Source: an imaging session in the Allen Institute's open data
# A motor cortex neuron that answers the cue mainly when it has just won

A mouse was given water for activating one neuron in its motor cortex. For the first eleven trials the neuron did almost nothing. Then it burst, just before the twelfth start tone, and earned a drop. From there it won about two trials in three, and it did no better at the end of the session than in the middle.

That steady average hides streaks. After a rewarded trial, the neuron usually answered the next start with a burst within a fraction of a second. After a failure it usually let the start pass, although other cells in the same field registered it. The burst itself was nothing new. Before the task, the neuron was already producing such bursts, with many of the same partner cells, at moments when the animal seems to have moved. In this session the cortex appears to have called up an existing pattern, and called it up most easily just after it had paid off.

## The circuit and the task

Layer 2/3 of motor cortex is a network of interconnected excitatory cells that receives sensory and frontal input and drives the deeper output layers. A brain-computer interface lets the experimenter choose one of these cells, the conditioned neuron, and make reward depend on it alone.

Other work on this task found that mice raise the conditioned neuron's activity within minutes, while most surrounding cells change little. Hit rates rose by an average of 23% by trial 40, and local connections changed, especially those of cells active before the trial starts (Daie and colleagues, 2026, bioRxiv preprint, PMC12991118). The measurements that follow come from one session in one mouse.

The mouse was a head-fixed, five-month-old male whose excitatory neurons carried the calcium indicator GCaMP6s. Twenty-six hand-picked cells, 125 µm deep in primary motor cortex, were imaged about 19 times a second. I call the 25 that did not control reward the neighbours. They were watched for 5.6 minutes before the task and then through 109 trials lasting 17 minutes.

Each trial began with a water spout returning to its distant position, followed 0.18 s later by a tone. The conditioned neuron's fluorescence then drove the spout towards the mouth. Moving it 6 mm within 10 s made a hit, and a lick released the water. The next tone came 1.5 s after a miss, but at least 4.2 s after a reward, once the neuron had gone quiet. Activity is given as ΔF/F, the rise in fluorescence relative to baseline, so 1 means a doubling. A burst here means a calcium event larger than 1; single spikes were not resolved.

## 1. Success arrived as a step and then stayed level

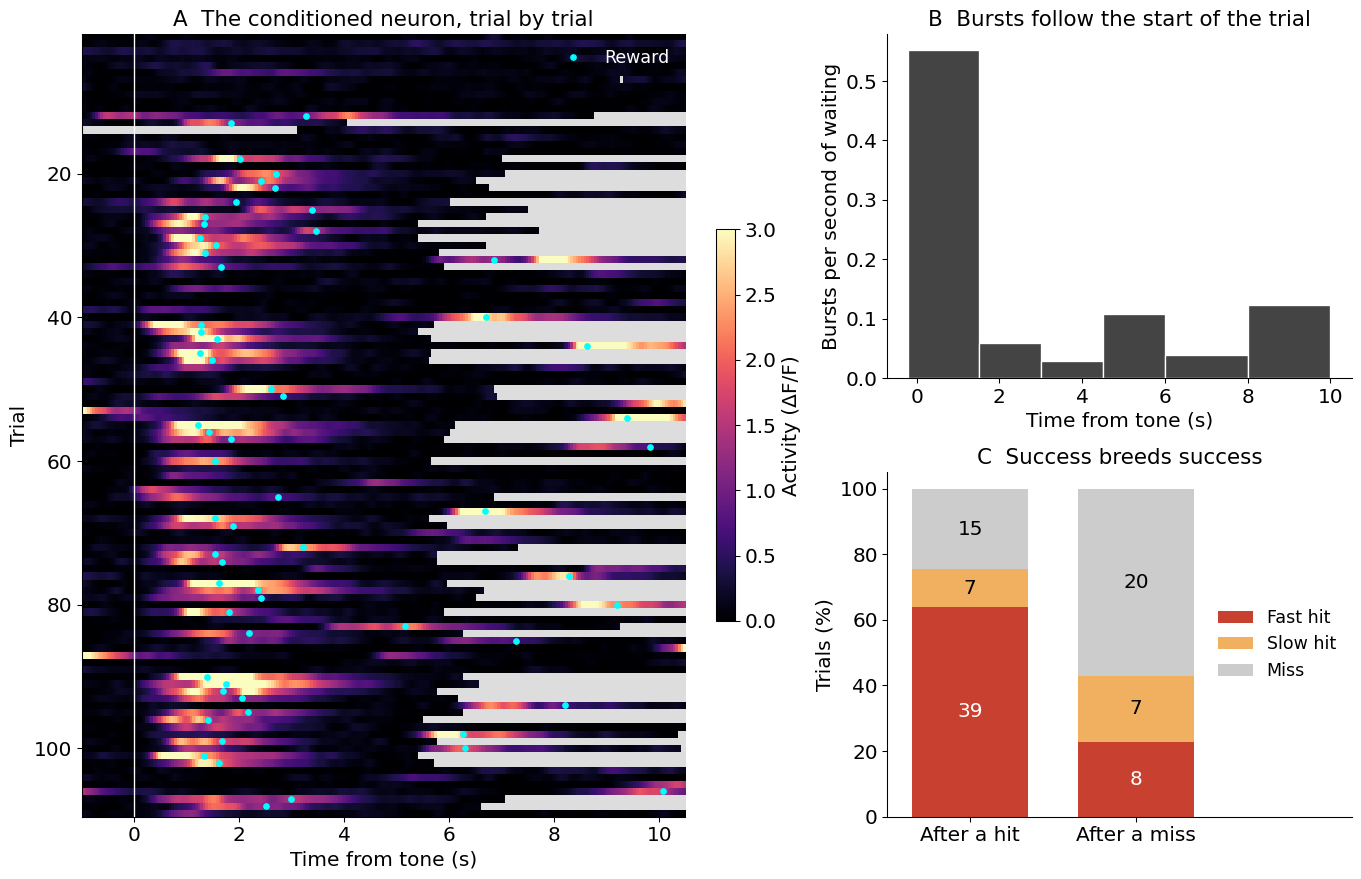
Panel A shows the conditioned neuron on every trial, with grey marking the next trial or missing signal. It produced no burst in the first two minutes. Its first burst began about 0.9 s before the twelfth tone and carried on into the trial, so that first reward may have been luck. The next trial was also a hit, four misses followed, and by trial 20 the neuron was winning regularly. From trial 12 onward it won 62 of 98 trials: 31 of the first 49 and 31 of the last 49.

The experimenter made the spout about 28% more sensitive at trials 11 and 12, right at the turning point. That helped, but it does not explain the change in the cell. At the easier setting, one of the first eleven trials might just have succeeded, and the other ten would still have fallen short.

The neuron burst 5.3 times a minute from the first success onward, against 2.2 before the task, when there were no tones or water. Its bursts were no larger. The biggest before the task reached 8.1 ΔF/F, and the biggest during it 5.8. Its earlier activity, matched for baseline brightness and played through the same rule, would have won roughly 21% of trials, compared with the actual 63%.

The step should not be read as learning from scratch. In an aborted run less than three minutes earlier, at a more generous setting, this neuron won both completed trials in under 3 s. An abrupt step followed by a plateau suggests that the circuit entered a mode it already had. It gives little sign of gradual strengthening, though it cannot exclude fast plasticity.

## 2. The neuron burst at the start of a trial, or much later

Hits came in two groups. In 48 fast hits the spout arrived 1.2 to 3.4 s after the tone, with a median of 1.7 s. In 14 slow hits it took 5.2 to 10 s. None fell between. Typically 80% of the spout's steps came in the last second before arrival, so one burst did most of the work.

Over the first second and a half of a trial, the waiting neuron launched bursts at 0.55 per second. For the rest of the trial the rate was 0.07 per second, eight times lower (panel B). On fast hits that followed a hit, the burst began a median of 0.28 s after the tone.

A cell with its own rhythm of one burst every six seconds could mimic this during a winning streak. The burst did move with the tone, by 0.88 s for each extra second of pause after reward, but that pause depended on the neuron's own decay. Cleaner evidence comes after misses, when the tone followed a fixed clock and bursts were still three times as frequent at the start as later. The start of the trial therefore seems to act as a trigger. When the trigger fails, the neuron falls back on occasional self-timed bursts, and these produce the slow hits.

## 3. The trigger worked best after a reward

After a hit, the next trial was a fast hit 39 times out of 61, or 64%. After a miss it was a fast hit 8 times out of 35, or 23% (panel C). The gap appeared in both halves of the session. It was also far larger than expected if outcomes were reordered within blocks of ten trials (p < 0.001), which argues against a slow waxing and waning of interest.

The slow hits are the most telling cases. On those trials the start had failed to bring a quick success, just as on misses, but a late burst rescued the reward. Twelve of the 14 trials that followed were fast hits. A single late success was enough, it seems, to restore the response to the next start.

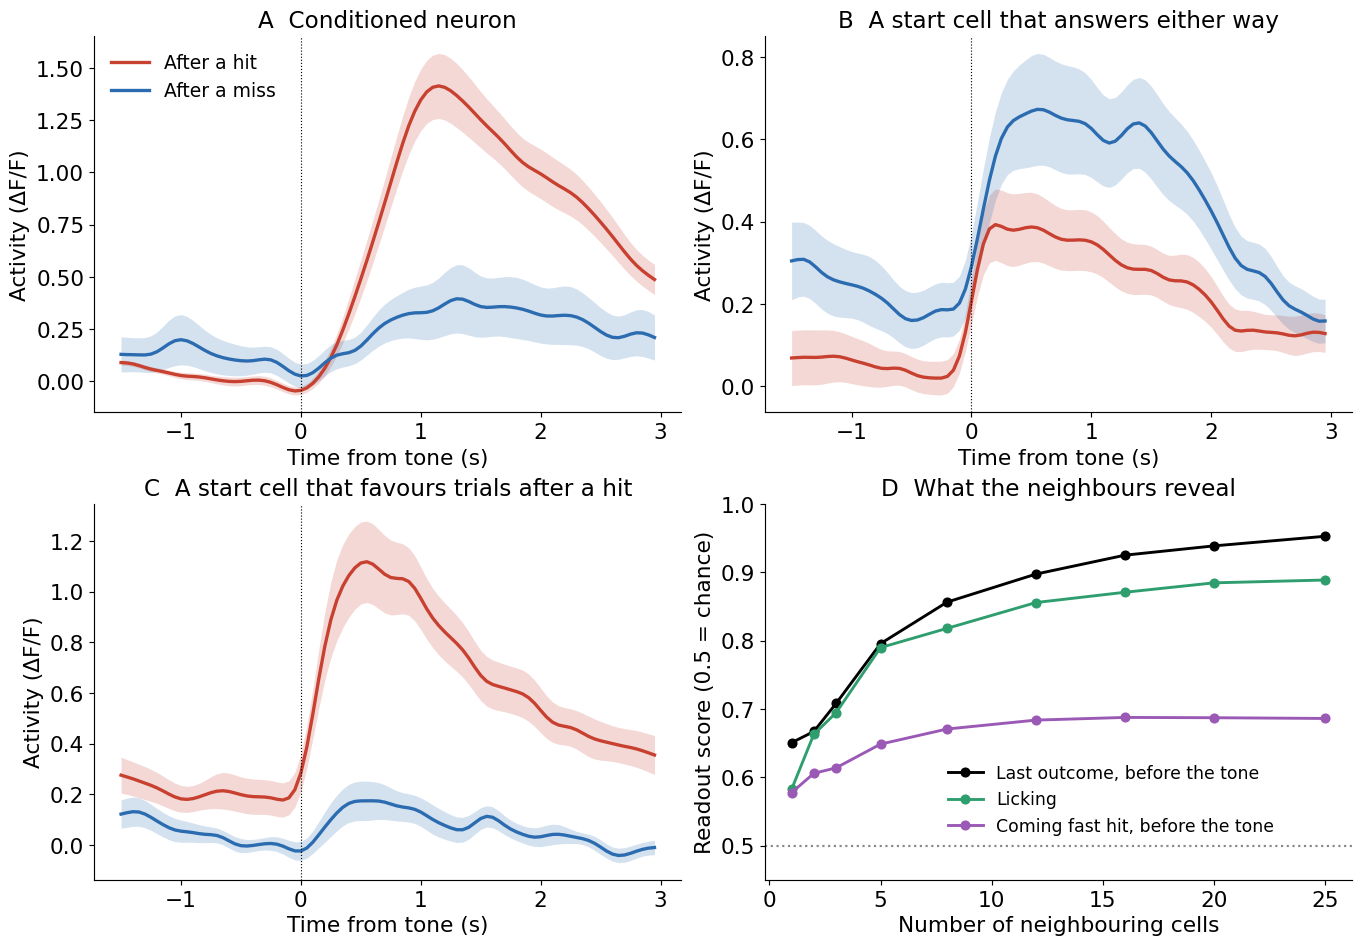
The conditioned neuron's average activity after the tone was about three times higher following a hit (panel A; bands show standard errors, and shared background light has been subtracted). Yet the cortex still responded to the start after a miss. Eight neighbours rose at the start of trials by more than the background; I call them start cells. The one in panel B rose by 0.32 after hits and 0.37 after misses. The background glow, which probably reflects many surrounding axons and dendrites, rose by about 0.09 in both cases. Another start cell shared the conditioned neuron's bias, rising by 0.62 after hits and 0.08 after misses (panel C), while three leaned the opposite way. These differences are borderline given the number of cells examined.

What varied, then, was whether the start of a trial developed into a burst. One possible mechanism is that the reward, or the burst and action that earned it, leaves the animal or this circuit more ready to act for several seconds. A second is sensory. After a hit, the spout withdraws the whole way from the mouth, which should be a much more striking event than its short return after a miss. The real trigger could be the departing spout. Longer returns after near misses did not help: they preceded 2 fast hits in 12 trials, against 6 in 23 for shorter returns. That is weak evidence against the sensory account, and this task cannot separate the two.

## 4. The neighbours reflected the last trial better than the next

In the second and a half before a trial began, the neighbours revealed whether the previous one had been rewarded. On a scale where 0.5 is chance and 1 is perfect, measured on held-out trials, five random cells scored 0.80, twelve scored 0.90 and all 25 scored 0.95 (panel D). Some cells were still bright from the reward, and others were quiet after reward and active after failure. This need not be a stored memory: the indicator fades slowly, the mouse had just been drinking, and the spout was still at its mouth.

The same cells forecast a coming fast hit with a score of only 0.69, exactly what the previous outcome gave by itself. Among trials that followed a hit, their forecast fell to 0.53. These cells therefore showed no clear last-moment readiness signal, although a small sample could easily miss the preparatory cells described in other work.

Two observations point the other way. Two to four seconds before the tone, nearer the last reward, the neighbours scored about 0.7 on those same trials. And the conditioned neuron's own slight residual brightness forecast its next fast hit with a score of 0.80. Some of that is probably the tail of its last burst: larger bursts were followed by fast hits 23 times in 30, and smaller ones 16 times in 31. The vigour of one success may carry over into the next attempt.

## 5. The burst belonged to an existing, movement-linked pattern

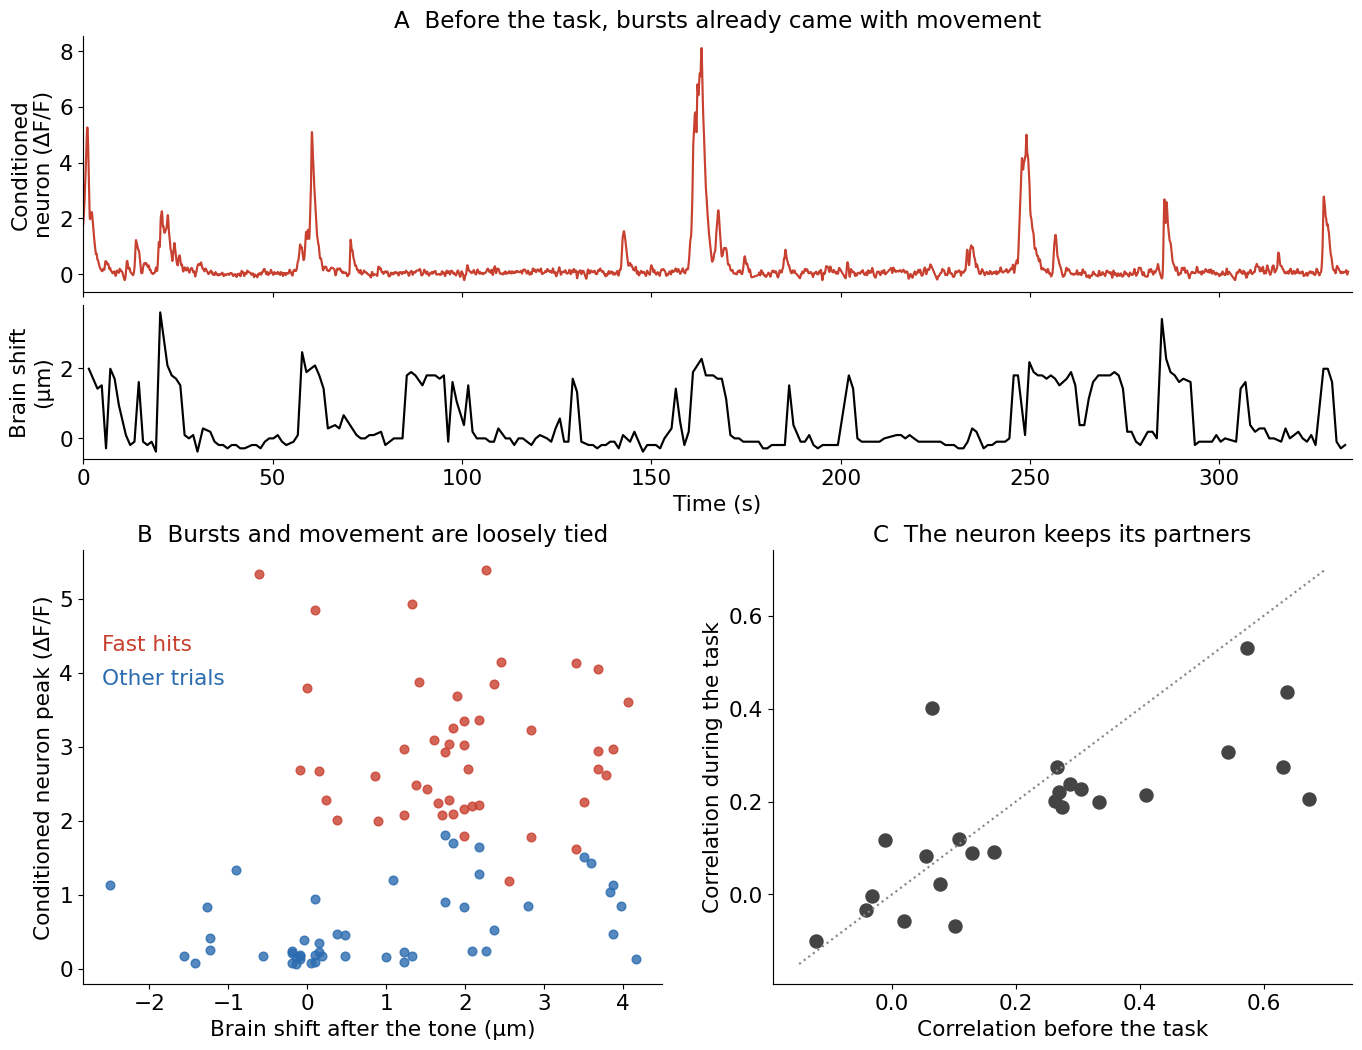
The mouse sat in a tube, so there was no running to measure. But small shifts of the brain, sampled about once a second, give an indirect sign of movement or a change of posture. Before the task, the brain was displaced by about 2 µm for 29% of the time. It was displaced for 90% of the moments when the conditioned neuron was bursting (panel A).

The link persisted in the task. The neuron burst early on 47 of 59 trials in which the brain shifted by more than about 1 µm after the tone, and on 11 of 37 in which it did not (panel B). Such shifts came on about three-quarters of trials after a hit and half after a miss, so the streaks may belong to the whole animal. Tongue contact followed burst onset by a median of 1.3 s, and came just 64 ms after the spout arrived. That is about half a cycle of this mouse's seven-per-second licking, as if the tongue were already going.

Displacement of the image is unlikely to have created the bursts. They rose quickly and decayed over seconds, as calcium signals do, and equally large shifts often occurred with the neuron silent. During bursts the neuron brightened by 1.8 ΔF/F while three nearly silent cells brightened by about 0.1. Away from licking, 18 of the 26 cells brightened with brain displacement and one dimmed. Correlations reached 0.52, and the conditioned neuron's was 0.42. Values near 0.2 also occurred in nearly silent cells and probably reflect background.

The neuron also kept much of its company. Neighbours that were most correlated with it before the task tended to remain so during it, with a rank correlation of 0.77 across the 25 cells (panel C), or 0.79 with background removed. But the pattern was no exact copy. The five strongest correlations fell from about 0.6 to 0.35 on average, and the three cells that rose most with bursts before the task rose less than half as much during it. One cell was a clear newcomer, its correlation climbing from 0.06 to 0.40.

The likeliest reading is that the mouse won by repeating an action in which this neuron already took part. Which action is unknown. Shared drive from that action could preserve the partnerships without any direct connections between the cells.

## 6. Other cells rose around the burst, and one marked the wait

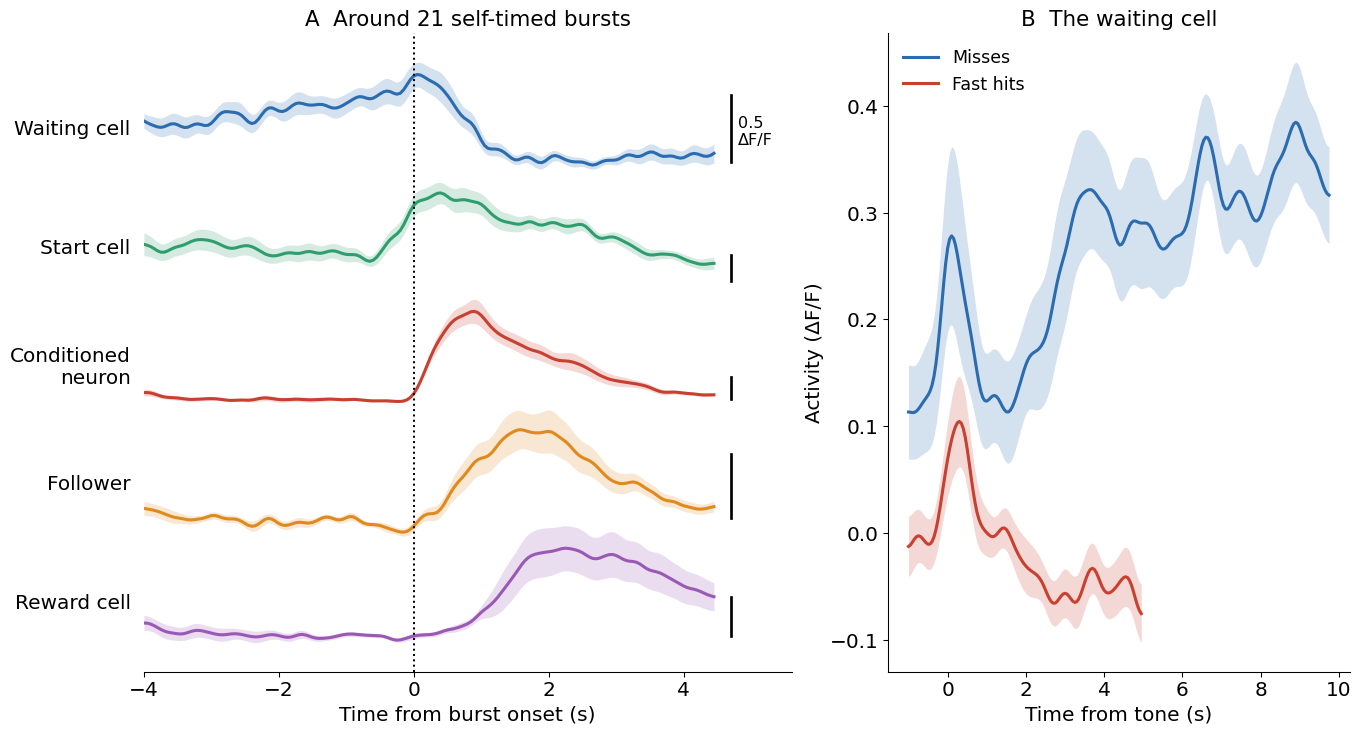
Twenty-one bursts began well after the tone, and about half of the neighbours rose with them. Broadly, the same cells joined self-timed and triggered bursts, with a rank correlation of 0.65 between their responses to the two kinds.

Panel A shows averages for selected cells; each scale bar is 0.5 ΔF/F. A start cell reached half its peak about 0.4 s before the conditioned neuron did, although no tone had sounded. It may therefore signal the beginning of an action as much as a sound, though no neighbour's lead was statistically secure. A follower lagged the conditioned neuron by about 0.45 s. Two reward cells came last, lagging by about 1 and 1.6 s. Because the bursts moved the spout, and 15 earned water, this order may come from outside the circuit. Each reward cell responded strongly to 44% of rewards, and neither rose on average after unrewarded bursts. They could reflect water, sustained licking or swallowing, although one also joined large bursts before the task, without any water.

The most unusual cell was the one that dimmed with movement. It rose briefly at the start of trials. On misses it then climbed from 0.14 early in the trial to 0.32 in the second half, whereas after fast hits it stayed quiet (panel B). It stood at 0.50 just before self-timed bursts and fell to 0.01 within about two seconds. It fell after five of the six unrewarded bursts too, so water was probably not what silenced it.

This waiting cell alone identified the previous outcome with a score of 0.88. It might carry an urge to act that is discharged by the attempt. Stillness alone seems not to drive it, since it was nearly silent before the task, when the brain was mostly still. It was a dim cell, but the coarsely measured brain motion explained less than a tenth of its variation.

Behaviour was easy to read from a few cells. Five random neighbours identified moments of licking with a score of 0.79, and all 25 reached 0.89. The conditioned neuron alone scored 0.88, partly because its bursts were what brought the spout within reach.

## 7. Most cells kept their roles, with two striking exceptions

Cells had much the same time course around reward in the first 31 hits as in the last 31. The median correlation was 0.81, close to the 0.83 between alternate hits, so most of the mismatch was trial-to-trial noise. Sixteen of the 26 cells exceeded 0.7. The conditioned neuron scored 0.97, and its average activity around reward was unchanged, at 0.88 early and 0.90 late.

The clearest change in strength came in one of the two reward cells, which kept its timing but faded from 1.08 to 0.18 between the first and last thirds of the rewards. Licks per rewarded trial fell from about 14 to 10 over the same span. Declining thirst might explain both, although the cell did not track licking from one reward to the next. Loss of focus is unlikely: the cell's baseline dimmed by only 7%, and the imaging plane drifted by about 1 µm.

The other exception belonged to the opening failures. One neighbour averaged 4.2 ΔF/F for nearly a minute while the conditioned neuron lay quiet. It fell silent a minute before the first reward and, despite a few brief flares, averaged only 0.19 thereafter. The cortex was thus far from idle during the early misses. A tempting guess is that the mouse was trying a different action, one that engaged the wrong cells.

## What this suggests about the circuit

In this mouse, control of a single neuron looked like control over when a larger, partly familiar pattern occurred. The pattern's time course was largely steady through the task, while the chance of launching it at the start of a trial changed almost threefold with the last outcome. A learning curve averaged over trials would hide that dependence, and could mistake the beginning of a streak for a lasting change in the circuit. Giving free water after some misses, or withdrawing the spout the full distance without reward, would test whether the water or the departing spout prepares the next burst.

